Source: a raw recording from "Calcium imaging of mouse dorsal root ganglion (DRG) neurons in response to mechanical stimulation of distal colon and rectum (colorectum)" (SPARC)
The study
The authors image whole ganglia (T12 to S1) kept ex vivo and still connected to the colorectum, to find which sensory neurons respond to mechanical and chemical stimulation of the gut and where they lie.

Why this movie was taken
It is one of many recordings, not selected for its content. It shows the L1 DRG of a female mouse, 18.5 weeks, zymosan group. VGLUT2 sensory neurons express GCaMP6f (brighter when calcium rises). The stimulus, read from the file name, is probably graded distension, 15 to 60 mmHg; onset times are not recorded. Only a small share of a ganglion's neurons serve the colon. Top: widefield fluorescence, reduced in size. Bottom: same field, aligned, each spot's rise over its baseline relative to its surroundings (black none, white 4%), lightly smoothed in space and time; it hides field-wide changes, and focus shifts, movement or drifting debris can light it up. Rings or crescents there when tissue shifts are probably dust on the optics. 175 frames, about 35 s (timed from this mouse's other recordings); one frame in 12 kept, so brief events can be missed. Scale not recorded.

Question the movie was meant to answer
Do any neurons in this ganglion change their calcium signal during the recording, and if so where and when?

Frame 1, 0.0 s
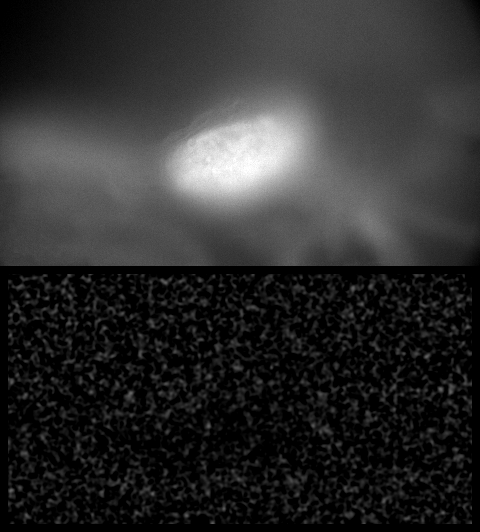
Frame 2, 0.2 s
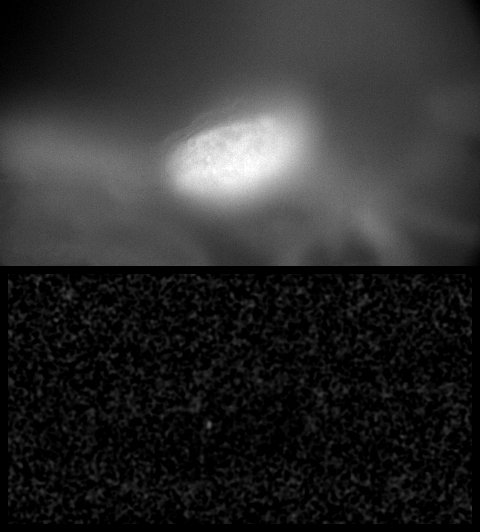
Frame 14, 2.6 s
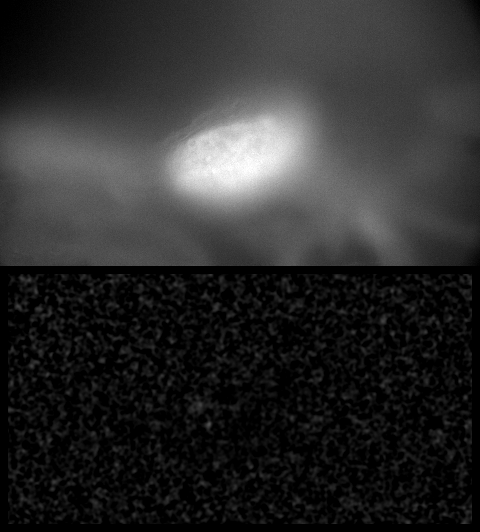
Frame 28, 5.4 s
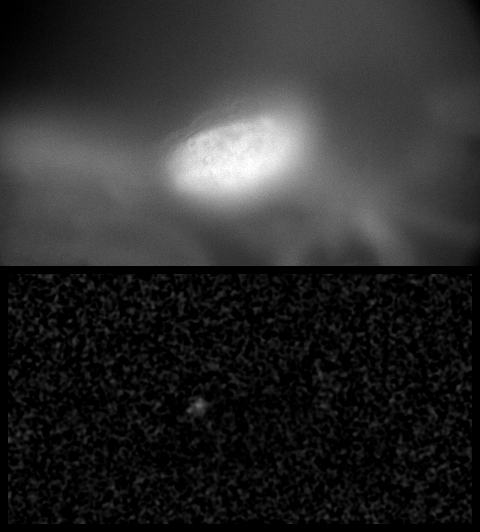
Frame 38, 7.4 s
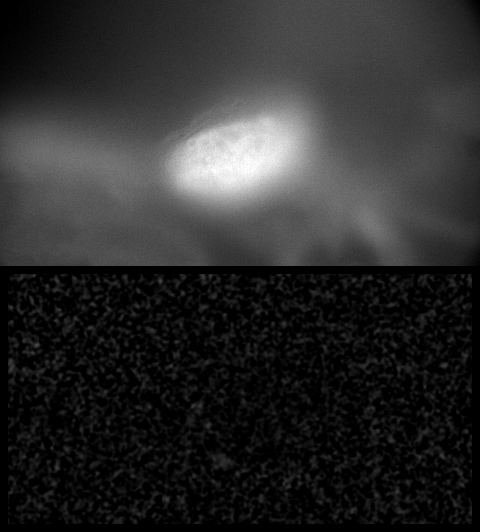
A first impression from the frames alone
One neuron or small neighbouring group holds raised GCaMP6f for about 7 s, then never recurs. Seen: a filled patch builds in the first second, is brighter from about 3 s, peaks near 5 s and is near noise by about 7.4-7.8 s. It stays in place, and no blank margin is present. Known: GCaMP6f in DRG somata usually falls within 1-2 s of a spike. Inference: repeated firing fits best. A single bout with no recurrence for 27 s is unusual for a low-threshold afferent under stepped pressure, but would fit an adapting or high-threshold cell, a spontaneous bout, or a stimulus given only early. The notes place a gut-responsive soma at this core in another recording, which makes a colonic link possible but not shown.

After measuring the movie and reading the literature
A sensory-ganglion patch glows before the gut stretch
In one recording of a mouse sensory ganglion still connected to the gut, a faint blurred patch (probably one or more out-of-focus nerve cells) brightened before the first gut stretch seems to have begun, faded soon afterwards, and did not return during the three later stretches.

This is one event in one movie. No valve log, unstimulated recording, depth series or full-rate trace was available, so its cause, its ending and any link to the gut are untested.

The ganglion contains a faint, blurred patch that really brightens. In the raw panel it rises to 1.2-1.5% above its surround by about 3-5.5 s, begins to fall at 5.0-5.4 s and is gone by 8.0-8.5 s. The largest of 237 control places reached 0.23%, against 1.29% here. Late frames matched for position or for sharpness lack it. It is visible without registration too, so alignment did not create it, though the fall is then slower, with a remnant to about 11 s. Reduction in size and keeping one frame in 12 cannot produce a local plateau lasting seconds, but they hide single spikes.

The first reader's picture needs two corrections. First, the patch is too broad for an in-focus soma: sigma 5.6 pixels, against 2.2 in a sharp cell about two pixels away at the same focus. Core, lobe and halo rise together. One or a few neurons out of focus fit best; a neighbouring group remains possible.

Second, timing argues against a distension response. Tissue motion offers an inferred clock: shifts in this ganglion's other distension recording, and displaced epochs here at frames 62-81, 94-117 and 126-149, match the published four 5-s steps. Drift before the first step starts at frame 19-22, after the patch had been rising for 3 s. The patch is absent in 3 of 3 later, stronger steps. It therefore began before stimulation, although its peak overlaps the likely start of step 1.

Early activity is common here. By one rule, a spot is active before marked motion in 5 of 5 other movies, one of them confounded by motion, and one from a saline mouse. That makes inflammation an unnecessary explanation, and it also keeps alive a less interesting one: firing linked to the start of recording or illumination (12%). Baseline firing in mouse colonic splanchnic nerve ex vivo is published, as are spontaneous calcium transients in a lumbar ganglion. The laboratory's paper describes evoked responses; I found no mention of this activity in what I read.

The unusual reading, that mild distension silenced an active cell, drops to 5%: one event, a fall about 1 s after drift onset, and a focus change at the same time. The practical lesson is to separate early activity from evoked responses. Full-rate frames with the valve log and a sham recording would decide it.

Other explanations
1. Small neighbouring group firing together, perhaps coupled (about 20%). For: lobes with shared time course. Against: one defocused source seen through overlying somata does the same; 5 frames per s cannot separate them.
2. Recording-start or light-onset activity (about 12%; still neuronal, but triggered). For: by one rule a spot is already active early in 6 of 6 movies, 7 of 19 spots in all (6 of 6 and 7 of 19 include the motion-confounded one), while few are raised at the end. Against: the patch climbs for 3-5 s, is local, and early spots elsewhere begin at different times (about 1.4 s in Lyr2_3s_S, 2-3 s in Lyr1_3s_S).
3. Distension-evoked response (about 8%). For: peak overlaps the start of drift at frames 19-22. Against: rise begins by about frame 3, and 0 of 3 stronger steps evoke it.
4. Motion or focus artefact (whole event about 6%; shaping of the fall about 35%). For: fall coincides with drift and sharpness falling from about 11.2 to 10.3; its duration depends on registration. Against: matched-frame tests.
5. The sharp cell at (138,199) of Lyr2_3s_S (about 10%, overlaps the leading reading). For: about 2 px away. Against: same focus, yet its weak event has sigma 2.5 +/- 0.1 against 5.6 +/- 0.3 px.
6. Debris or bubble (about 3%); a static ring lies at about (142,192), but it looks the same in Lyr2_3s_S and the patch stays in place.

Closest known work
Nearest: PMC4220011 (opened, passages): mouse colonic splanchnic nerve recorded ex vivo has baseline firing of 1.4 +/- 0.3 spikes/s (multiunit). Same pathway and kind of ongoing activity; it is electrical, not imaged in somata, and not related to step onset.
PMC7991386 (opened, in part): same preparation, indicator and L1 range; evoked responses only in what I read.
PMC6513768 (opened, in part): same laboratory, lumbosacral ganglia; 5 s steps, return to baseline in 1-2 s, spikes usually above 3%, depth of field reaching 40-70 um; no ongoing events in the passages read. A 1.5% plateau is below the usual focal spike, as blur would give.
PMC11017743 (opened, passages): GCaMP6s in vivo L4 ganglion, spontaneous transients in inflammation, mostly blocked by lidocaine; different ganglion, indicator and organ.
PMC7647397 (abstract only): deep sources spread laterally in widefield images of brain.
PMC9916822, PMC4602093 (abstracts only): neuron-glia coupling and glia in ganglia.
Left as new: only an imaged example of such activity in this preparation, with its timing against an inferred step clock.

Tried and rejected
Same neuron as the sharp cell in Lyr2_3s_S: not favoured, width differs 2.5-fold at the same focus. Lyr1 and Lyr2 distension files as simultaneous planes: motion traces differ and the patch is absent from Lyr1_2d. Shift-matched and sharpness-matched late frames: neither reproduces the patch. Recurrence: 0 of 3 later epochs. A tight coincidence of fall and step 1, as I first wrote, was dropped: a changepoint puts drift onset at frame 19-22. My first count of 3 of 5 movies was replaced by a one-rule count. The top-row brightening curve, common to several movies, was not used as a clock. Search for distension silencing ongoing afferent firing: no match among titles returned.

